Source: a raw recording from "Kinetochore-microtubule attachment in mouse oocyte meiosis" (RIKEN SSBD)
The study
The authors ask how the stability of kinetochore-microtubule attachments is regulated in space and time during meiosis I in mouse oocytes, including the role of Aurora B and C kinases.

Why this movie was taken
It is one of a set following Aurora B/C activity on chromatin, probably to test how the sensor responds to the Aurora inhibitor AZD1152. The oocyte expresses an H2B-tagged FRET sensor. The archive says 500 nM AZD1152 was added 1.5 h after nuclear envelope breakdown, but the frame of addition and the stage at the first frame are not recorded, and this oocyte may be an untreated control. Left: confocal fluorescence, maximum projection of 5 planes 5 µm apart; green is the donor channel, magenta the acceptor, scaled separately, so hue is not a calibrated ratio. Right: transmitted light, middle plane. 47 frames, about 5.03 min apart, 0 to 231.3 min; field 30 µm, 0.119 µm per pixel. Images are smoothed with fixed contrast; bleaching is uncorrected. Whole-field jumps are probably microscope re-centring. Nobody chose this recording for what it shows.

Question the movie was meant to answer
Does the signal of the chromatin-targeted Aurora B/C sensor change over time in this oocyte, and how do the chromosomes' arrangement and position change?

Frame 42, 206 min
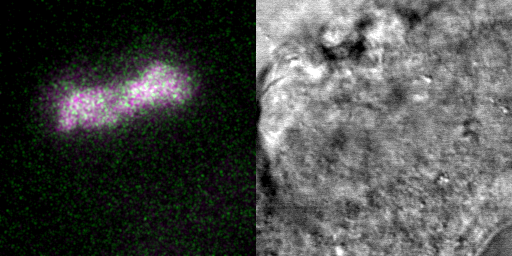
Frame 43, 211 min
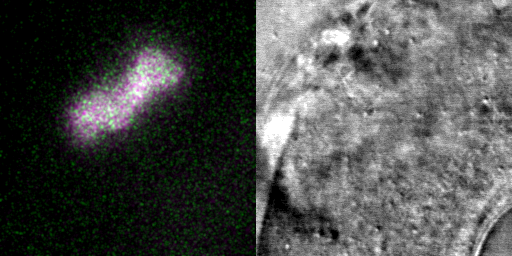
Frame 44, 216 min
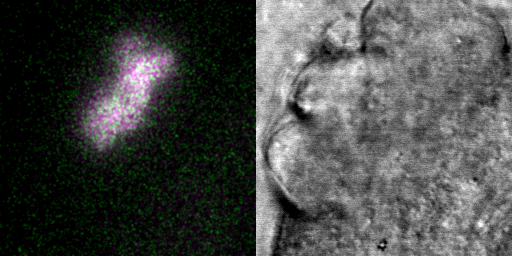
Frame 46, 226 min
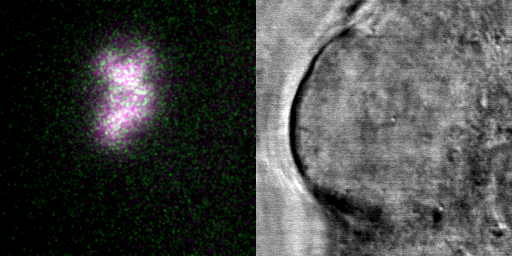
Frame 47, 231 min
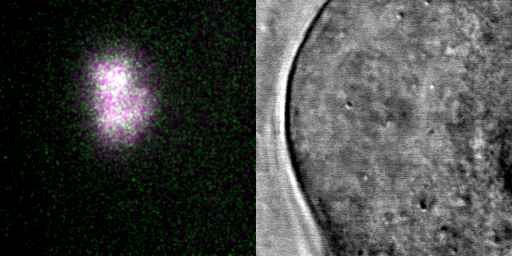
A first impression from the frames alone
Two cortical bulges face the two halves of the band, then become one cap as the chromatin compacts. Seen: at 216 min two rounded bulges separated by a sharp notch lie 4-6 µm from a band roughly along the cortex, one half of the band facing each bulge. The notch is gone at 221 min, a single cap about 19 µm across is present at 226 min, and the edge is smooth at 231 min while chromatin packs into one mass. Known: chromatin near the mouse oocyte cortex induces an actin-rich domain, and two separate chromatin masses lying along the cortex can each raise a bulge. Inference: the number of bulges may follow the number of chromatin masses, so collapse of the linked bivalents would merge two cortical signals into one and remove the furrow between them. This goes beyond simply calling it polar body retraction.

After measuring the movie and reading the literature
Failed polar body dents, then sinks back
In one mouse egg cell, a bump resembling a polar body looked dented into lobes at one time point and was smooth 15 minutes later; the two main lobes did not clearly match the two halves of the chromosome mass, so a failed polar body being taken back is the likeliest reading, though its cause was not tested.

The claim that cannot be tested here comes first: whether chromatin masses cause the bulges needs 3D membrane, actin and spindle images, and this movie has none.

In 1 of 4 oocytes, a cortical protrusion beside unseparated chromosomes shows two bulges and a notch at 216 min, and a smooth edge by 231 min. The notch is clear in a single frame. The chromatin band, 25.4 µm long at frame 38, shortens to 10.4 µm at frame 47. The first reader saw this correctly.

The stated match, one half of the band per bulge, is not supported. On the line joining the bulge apices the lobes lie at -2.4 and +2.7 µm, but the bulges at +2.6 and +12.4 and the notch at +6.1. Allowing for pick errors, the notch lies between the lobes in 0.3-0.4 % of trials. The same test succeeds in 5 of 5 frames of L11, where two masses sit under two lobes, so it can find a match.

Three results count against my reading. Projected radially, the notch sits just inside the lower lobe in 3 of 4 assumed geometries, though never at the waist. A second notch in the same frame falls between the lobes in 50-80 % of trials. And L11 itself fits one bulge per mass; I withdraw my earlier statement that its cleft shallows, because measured depth is not monotonic.

Timing is weak evidence. Lobe spacing fell from 13.3 to 5.1 µm before the notch was seen, then to 4.0 µm as it went, and the earlier edge is poorly resolved. The protrusion's shoulders stay about 20 µm apart over frames 40-46, which suggests one protrusion, temporarily lobed.

Projection could have produced part of this. The chromatin is a maximum projection of five planes 5 µm apart, while the outline is one transmitted plane, so the two need not lie at the same depth. The field re-centres and the band turns from 123 to 80 degrees over frames 44-47, so a tilted cut could create or hide a notch.

The nearest opened paper, PMC3937256, describes polar bodies that start and are retracted when Aurora B and C are disturbed. Two bulges over two DNA clusters are described in meiosis II (PMC8448345). What is left is a lobed outline in one frame of one oocyte. I judge a failing, resorbed polar body about 65 % likely; its cause, including any drug effect, is untested. None of the other 3 movies shows the proposed fusion. The source paper was unreadable beyond its abstract.

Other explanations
1. Midzone furrow between two chromatin-induced bulges, later regressing (about 15 %). For: printed for meiosis II, where PLK1 inhibition abolishes the furrow (PMC8448345); the second notch falls between the lobes in 50-80 % of trials. Against: the main notch is not at the waist, and no midzone was imaged.
2. Bulge number follows chromatin-mass number, the first reader's idea (about 8 %). For: L11 has two lobes over two masses in 5 of 5 frames; in the main movie compaction and notch loss overlap, and lobe spacing falls 5.1 to 4.0 µm at frame 45. Against: both main bulges are nearer the lower lobe, at least three lobes for two masses, no two-bulge outline resolved when lobes were furthest apart, and no fusion in 3 of 3 other movies.
3. Change of plane or tilt alone, bulges persisting elsewhere (about 10 %; may also contribute to the best explanation). For: band angle turns from 123 to 80 degrees and the lower rim is partly out of focus at frame 45. Against: sharp single edge at frames 46-47. The inner dark band at frame 45 does not discriminate.

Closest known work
Nearest for the event: PMC3937256 (opened at passages). Dominant-negative Aurora C oocytes begin to extrude polar bodies, fail cytokinesis and retract them, likened to ZM447439 and AZD1152. Same: protrusion then loss with poor separation. Left as new: only a lobed outline at one time point, not mentioned in the passages read.
Nearest for the shape: PMC8448345 (opened at passages). In anaphase II two protrusions rise over two DNA clusters, the cortex facing the central spindle invaginates and one protrusion collapses. Differs: meiosis II, separated clusters aligned with bulges.
PMC6168559 (opened at passages): in meiosis I sustained protrusion needs an intact spindle; chromosomes alone gave small transient protrusions in 3 of 16. Differs: no linked band.
PMC3179692 (opened at passages): DNA beads induce actin caps; cap protrusion and midzone invagination are separate forces. Differs: meiosis II eggs.

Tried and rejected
Alignment test on the main notch: fails, with a positive control passing in 5 of 5 L11 frames. Radial projection: weaker, marginal mismatch. Second-notch alternative: between the lobes in 50-80 % of trials.
WITHDRAWN: my earlier statement that the L11 cleft shallows while its masses stay apart. Measured depth is 3.5, 4.7, 1.8, 0.9, 3.5 µm over frames 42-46, not monotonic; frame 47 was not measurable.
Inner dark band at frame 45: not specific. Gross blur: transmitted sharpness 14.6, 13.6, 13.6, 13.5, 14.2 over frames 43-47, which does not fix the depth.

